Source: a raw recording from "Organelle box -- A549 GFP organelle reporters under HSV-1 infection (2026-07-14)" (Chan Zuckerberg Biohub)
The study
Live A549 human lung adenocarcinoma cells, each well carrying one GFP-tagged organelle marker, are left uninfected or given mCherry-tagged herpes simplex virus 1 (HSV-1) at MOI 3 and imaged every 3 h on a spinning-disk confocal.

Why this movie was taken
It is one of 32 infected fields (wells C5, D5) filmed with this marker, alongside 18 uninfected fields (A5, B5); it was not chosen for what it shows and may be uneventful. Well C5, one field, four panels: top left, GFP-PNPLA2 (lipid droplet marker), maximum projection that may not span the cells' whole depth; top right, label-free phase, one plane; bottom left, the virus's mCherry, which fills infected cells, one plane; bottom right, Hoechst (DNA), one plane. Six frames: 0, 3, 6, 9, 12 and 15 h after virus was added. 0.351 µm per pixel. Fluorescence has gamma 0.7 and fixed contrast; the brightest parts can saturate. Bleaching, drift and focus are uncorrected. Cells can move, divide or detach unseen between frames, and fields of one well may overlap.

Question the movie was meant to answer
Do the PNPLA2 reporter, cell shape, nuclei and viral mCherry signal change over 15 h after virus addition, and if so, when and in which cells?

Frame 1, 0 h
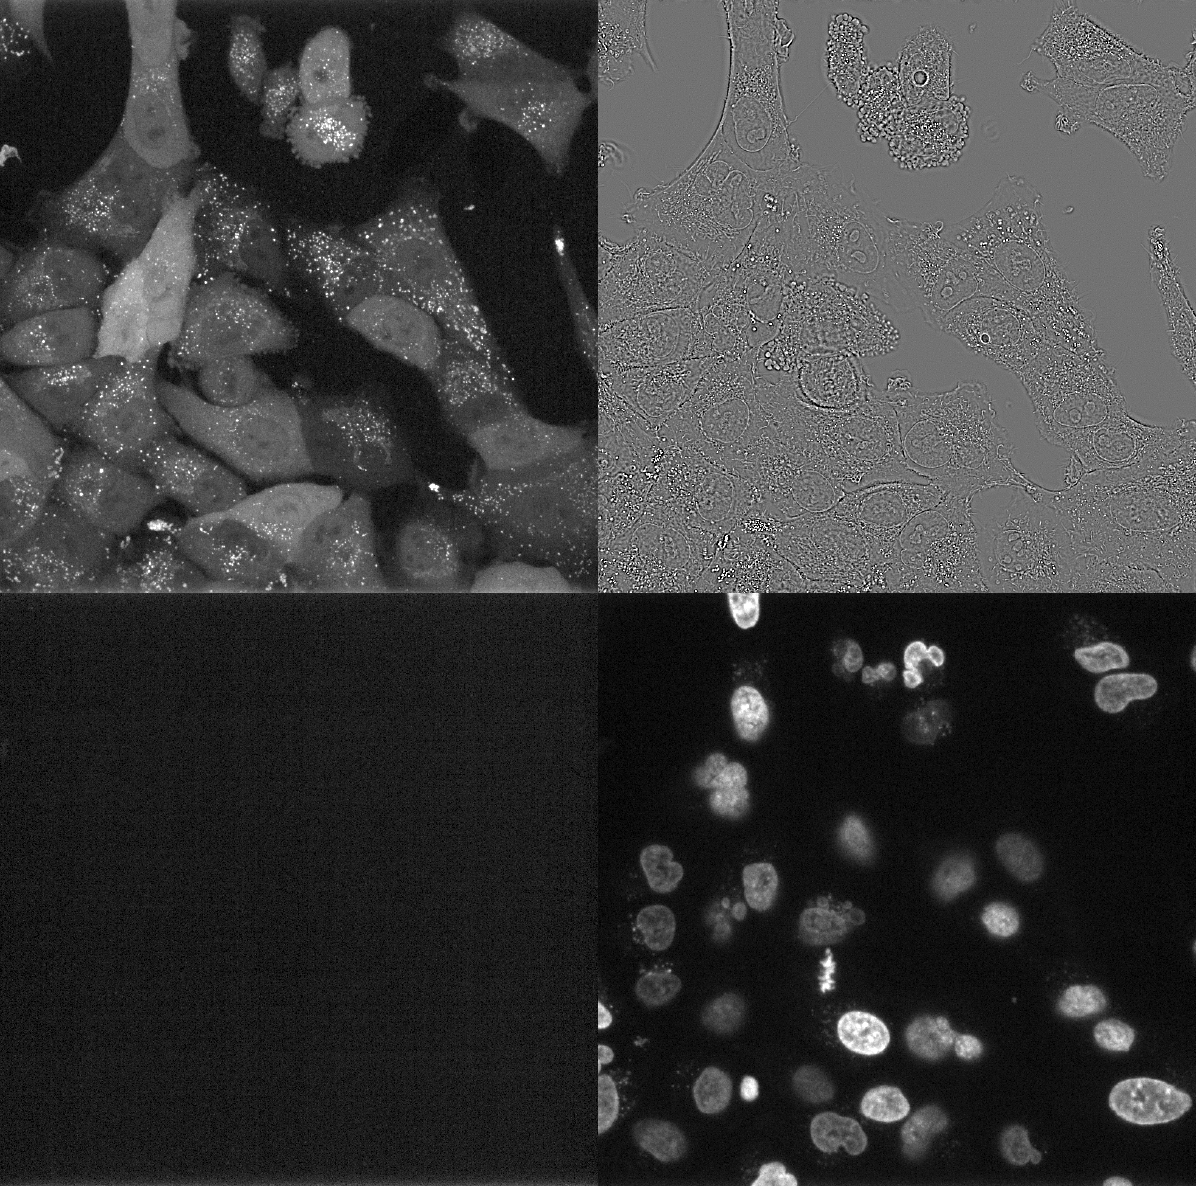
These A549 lung epithelial cells store neutral lipid in droplets and release fatty acids from it with PNPLA2 (ATGL), the lipase that starts triglyceride breakdown at the droplet surface. The tagged lipase marks that site: most cells carry clusters of bright puncta, often beside the nucleus, over a diffuse pool that is presumably unbound protein. Cells differ widely in the diffuse level and in puncta number, so each cell is best compared with itself.

HSV-1 enters by membrane fusion, delivers its DNA to the nucleus and expresses genes in a cascade, reshaping the nucleus and the cytoskeleton. At MOI 3, about 95% of cells should receive virus if infectious particles distribute randomly. The experiment asks whether droplets, shape and chromatin change as mCherry appears.

At 0 h no cell shows mCherry above background, as expected before viral gene expression. Most cells are flat and spread, in a patchy sheet with open gaps. One rounded cell in the sheet has its chromosomes aligned in a metaphase plate, so the population is cycling. Some cells are already abnormal: a small cluster in the gap has knobbly, blebbing surfaces and lobed or fragmented nuclei, so these cells may be incompletely spread or stressed, and several attached cells have multilobed nuclei. These defects predate any viral effect and should not be credited to infection later.

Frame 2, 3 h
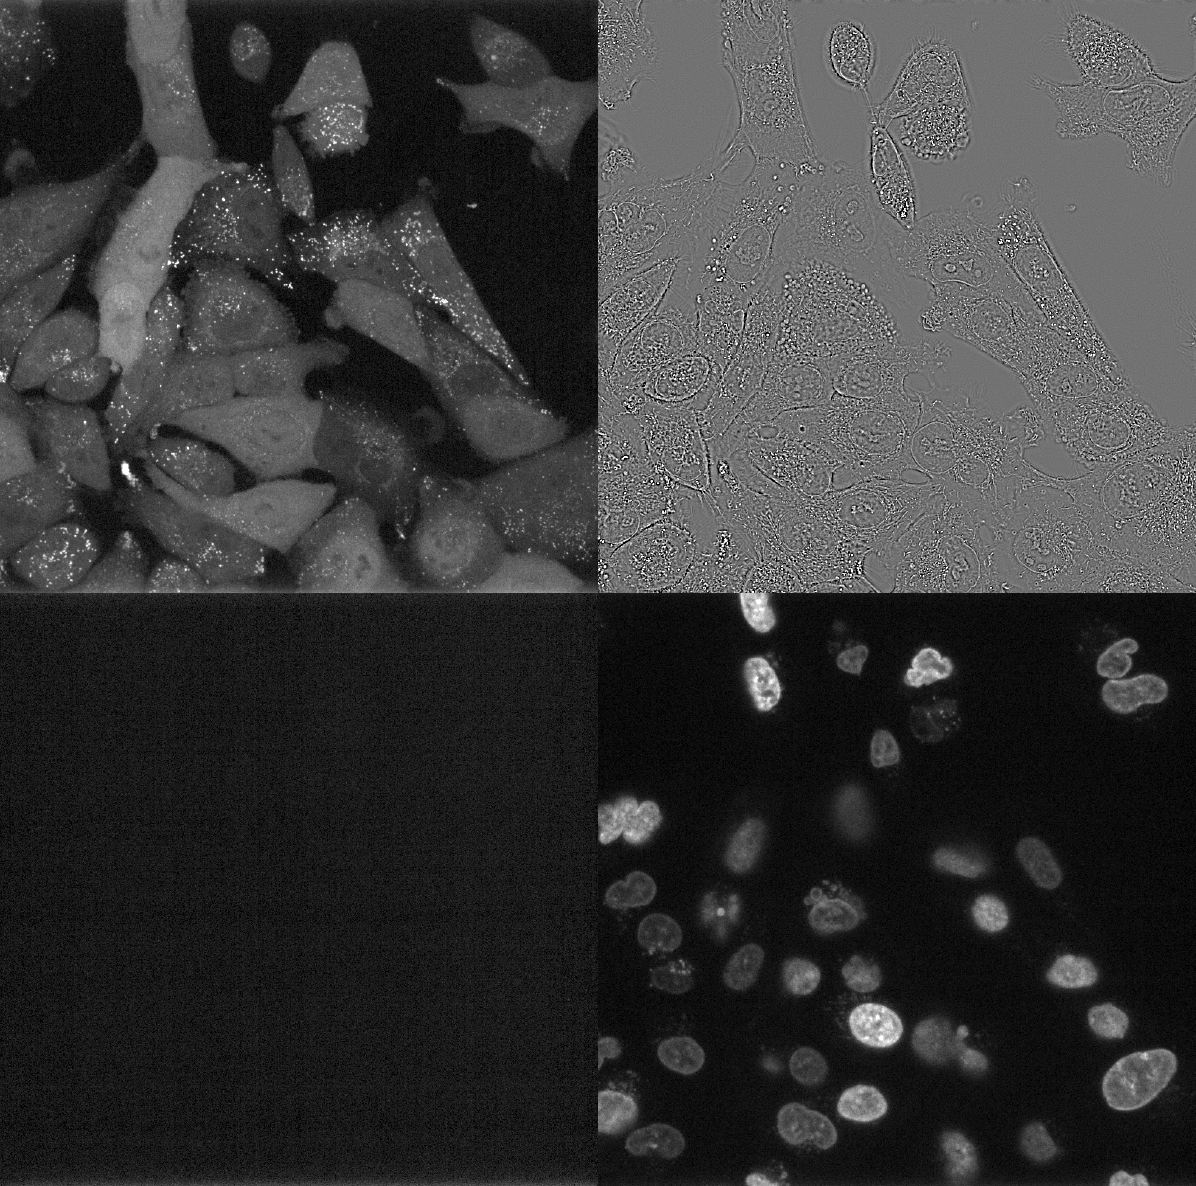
The A549 cells are still behaving almost like an uninfected population: they divide, crawl and spread, and the area they cover hardly changes. Viral expression is at most beginning. The puncta-rich lower cell of the gap cluster carries a trace of mCherry barely above background, and no other cell does. That does not mean virus has failed to enter the rest, because early viral genes could already be active while the reporter is unexpressed, immature or too faint.

The metaphase cell has completed mitosis, leaving two similar nuclei side by side, separated across the former plate, in two flattened cells. The knobbly cells in the gap have partly recovered: they are smoother, two are now spindle-shaped or oval and joined by a thin strand, and the lobed nuclei are more compact. Transient blebbing or incomplete spreading fits them better than death.

Several cells show fewer or fainter PNPLA2 puncta over a persistent diffuse pool, while others remain rich in them. Bright puncta fall by about 30%, but uninfected fields lose a similar share for the area their cells cover over the same 3 h. Bleaching, focus or a culture-wide change in droplets can therefore explain this early loss without virus.

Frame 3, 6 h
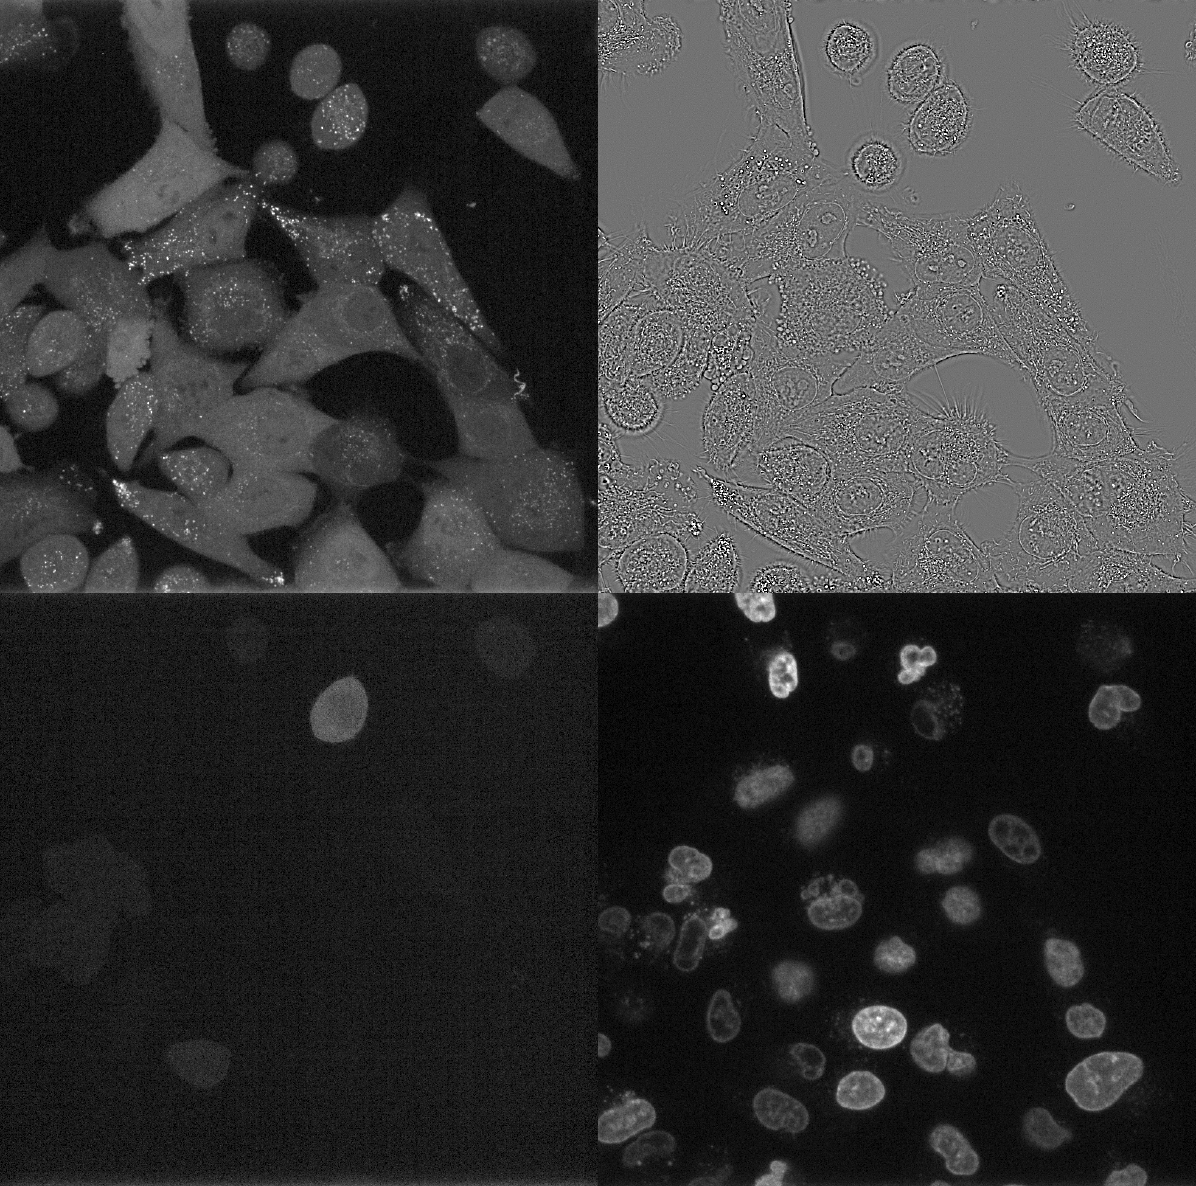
Viral gene expression is now clear, and the sheet is starting to pull apart. One gap cell, with only a trace of mCherry at 3 h, is plainly positive. Several others are faint: two rounded gap cells, a patch within the sheet and one compact cell lower down. An oval cell in the sheet and the long cell at its free edge carry traces just above background. At MOI 3 this uneven onset probably reflects differences in viral dose and cell state, so mCherry-negative does not mean uninfected.

The clearly positive cell has rounded up, and its dim nucleus keeps Hoechst mainly at the rim. The compact lower cell's nucleus is similar. Chromatin pushed outward fits growing viral replication compartments, although the brightest cell's nucleus was already dim at 3 h. The two trace-positive sheet cells also have dark hollows in their nuclei, and so does a small round gap cell with no detectable reporter.

The gap cells pull in their edges, some leaving retraction fibres, and the sheet opens too: covered area falls from about two-thirds to 57% of the field while uninfected fields keep filling in. Most retracting cells lack mCherry, so adhesion and cytoskeleton probably weaken in this well before the reporter is detectable. Positive cells keep PNPLA2 puncta. Across the field bright puncta drop about 30% over these 3 h, a loss uninfected fields do not show, though retraction and loss from view may contribute.

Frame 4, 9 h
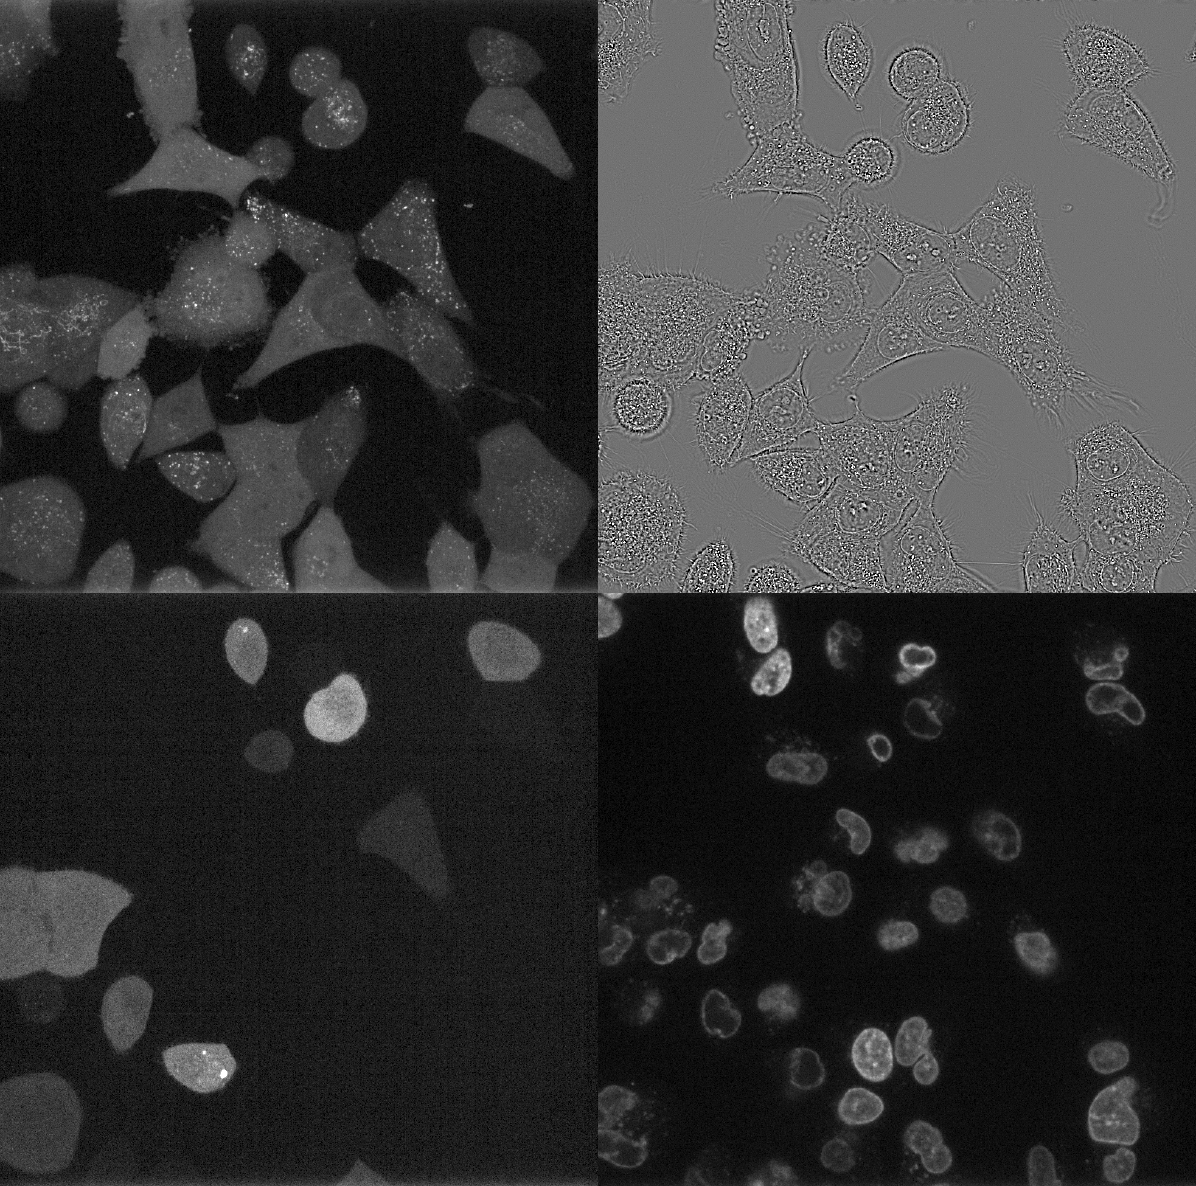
Viral expression is spreading and intensifying: the first positive cell is brighter, the faint 6 h cells are now clearly mCherry-positive, and several more have crossed threshold. The small round gap cell is the clearest case of nucleus before reporter, since it was hollow without detectable mCherry at 6 h. The oval sheet cell and the triangular one at its edge were also hollow at 6 h but already carried a trace of mCherry, so in them the two changes cannot be ordered. The brightest cell's neighbour and the lower cell of the separate pair now show a rim together with faint reporter. Chromatin displacement, probably by replication compartments, thus accompanies early reporter and at least once is seen before it.

The sheet is breaking into islands as cells shorten, leaving fine fibres across widening gaps. Covered area falls to 46% of the field while uninfected sheets keep closing. Reporter-negative cells retract too, so early infection or lost neighbour tension are both possible.

PNPLA2 now forms thread-like networks in the large positive patch, where puncta dominated at 6 h. The lipase may have moved onto other membranes, or droplets may have lined up. The brightest cell gathers its puncta into one cluster, while other positive cells keep scattered puncta. The patch's even mCherry across several nuclei could mean fusion, but a dark seam leaves adjoining cells possible.

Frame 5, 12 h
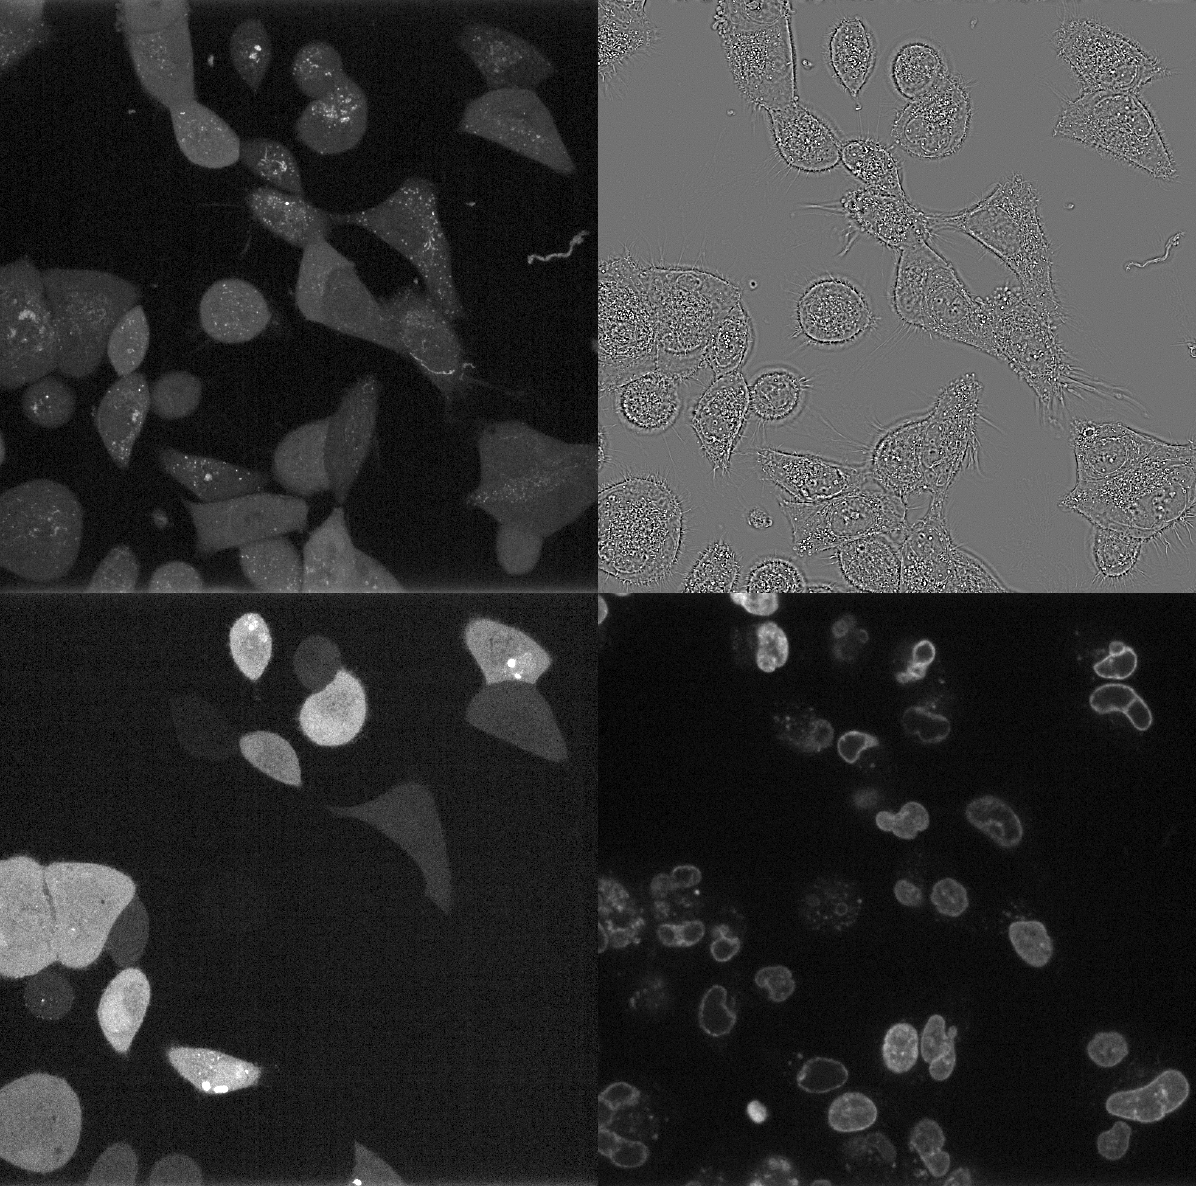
Viral expression is still recruiting cells. The first positive cell is levelling off, rising only about a fifth, while most other cells that started at 6 h still gain half as much again or double, and the teardrop (the former oval cell) more than triples. A cell beside the patch, with a lobed, mostly filled nucleus and no clear mCherry at 9 h, is now positive and rim-stained. The brightest cell's neighbour and the lower cell of the separate pair, both faint and rim-stained at 9 h, brighten severalfold. Nuclear change and reporter therefore mostly appear within one 3 h interval. In the compact lower cell, the nucleus is larger and hollow with a thin rim, consistent with expanding replication compartments. Bright mCherry spots in several strong expressers may be aggregates or lysosomal reporter.

PNPLA2 is concentrating into fewer, larger clumps in the teardrop, first-positive, compact lower and left patch cells, suggesting droplet clustering or fusion, or lipase redistribution. The faintly positive triangular cell keeps scattered puncta, so this may be a later stage.

Retraction goes on, to 37% of the field covered. A broad sheet cell has rounded into a ball with mCherry only just above background, so its rounding and onset fall in the same interval; a smaller cell beside the teardrop has rounded with no detectable reporter. One small, condensed, brightly Hoechst-stained remnant has appeared, probably a dead cell. The patch's seam is now a continuous dark boundary, favouring adjoining cells over fusion there.

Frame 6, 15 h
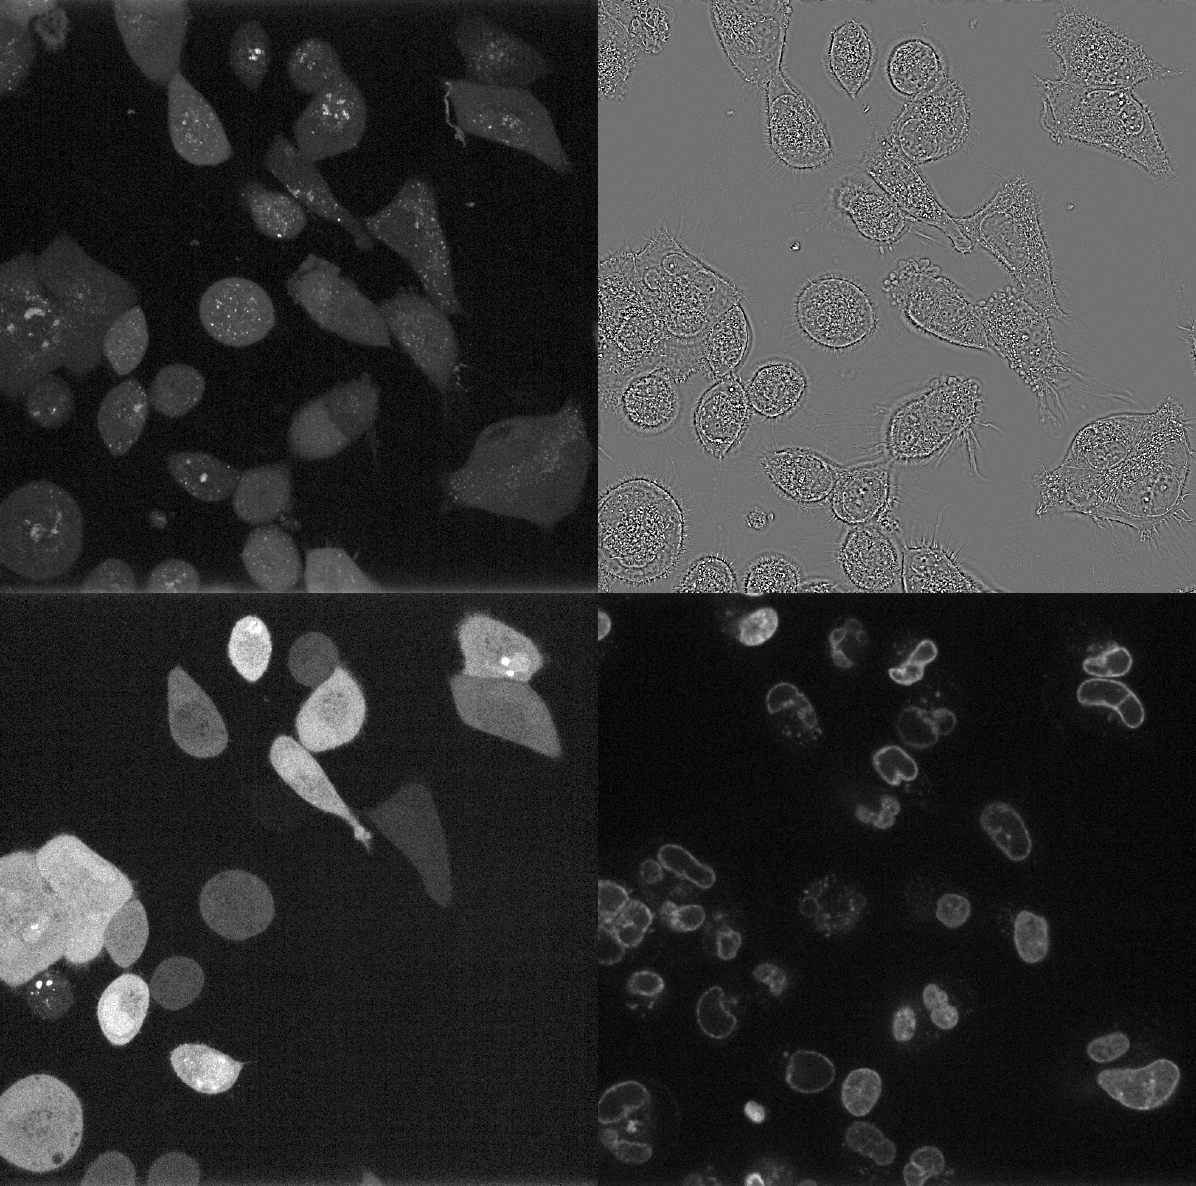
Viral expression is still spreading at 15 h: about two-thirds of the cells in view now carry mCherry. A smaller round cell beside the lower teardrop, rounded without detectable reporter at 12 h, is now positive, so rounding can precede reporter. The 12 h ball, then at the edge of detection, is now plainly positive. The upper gap cell, barely positive at 12 h, is much brighter with a rim-stained nucleus, while the triangular cell hardly brightens. Among the early starters, the first positive cell is flat and the compact lower and left patch cells gain less than a tenth, so their reporter is nearing a plateau.

PNPLA2 is gathering inward in more expressing cells: scattered puncta form central clumps in the large round cell and cluster in the lower cell of the separate pair. The newly bright ball keeps scattered puncta, supporting clustering as a later stage, though clumping alone does not measure lipolysis.

Another positive cell has stretched, trailing a thin tail, so infected cells can still move or be pulled. About a third of cells, mostly remnants of the sheet, remain mCherry-negative with filled nuclei, suggesting delayed infection, lower effective dose or resistance. In fibroblasts, many cells exposed to HSV-1 make viral transcripts but stay low, in abortive infections (PMC6570482).

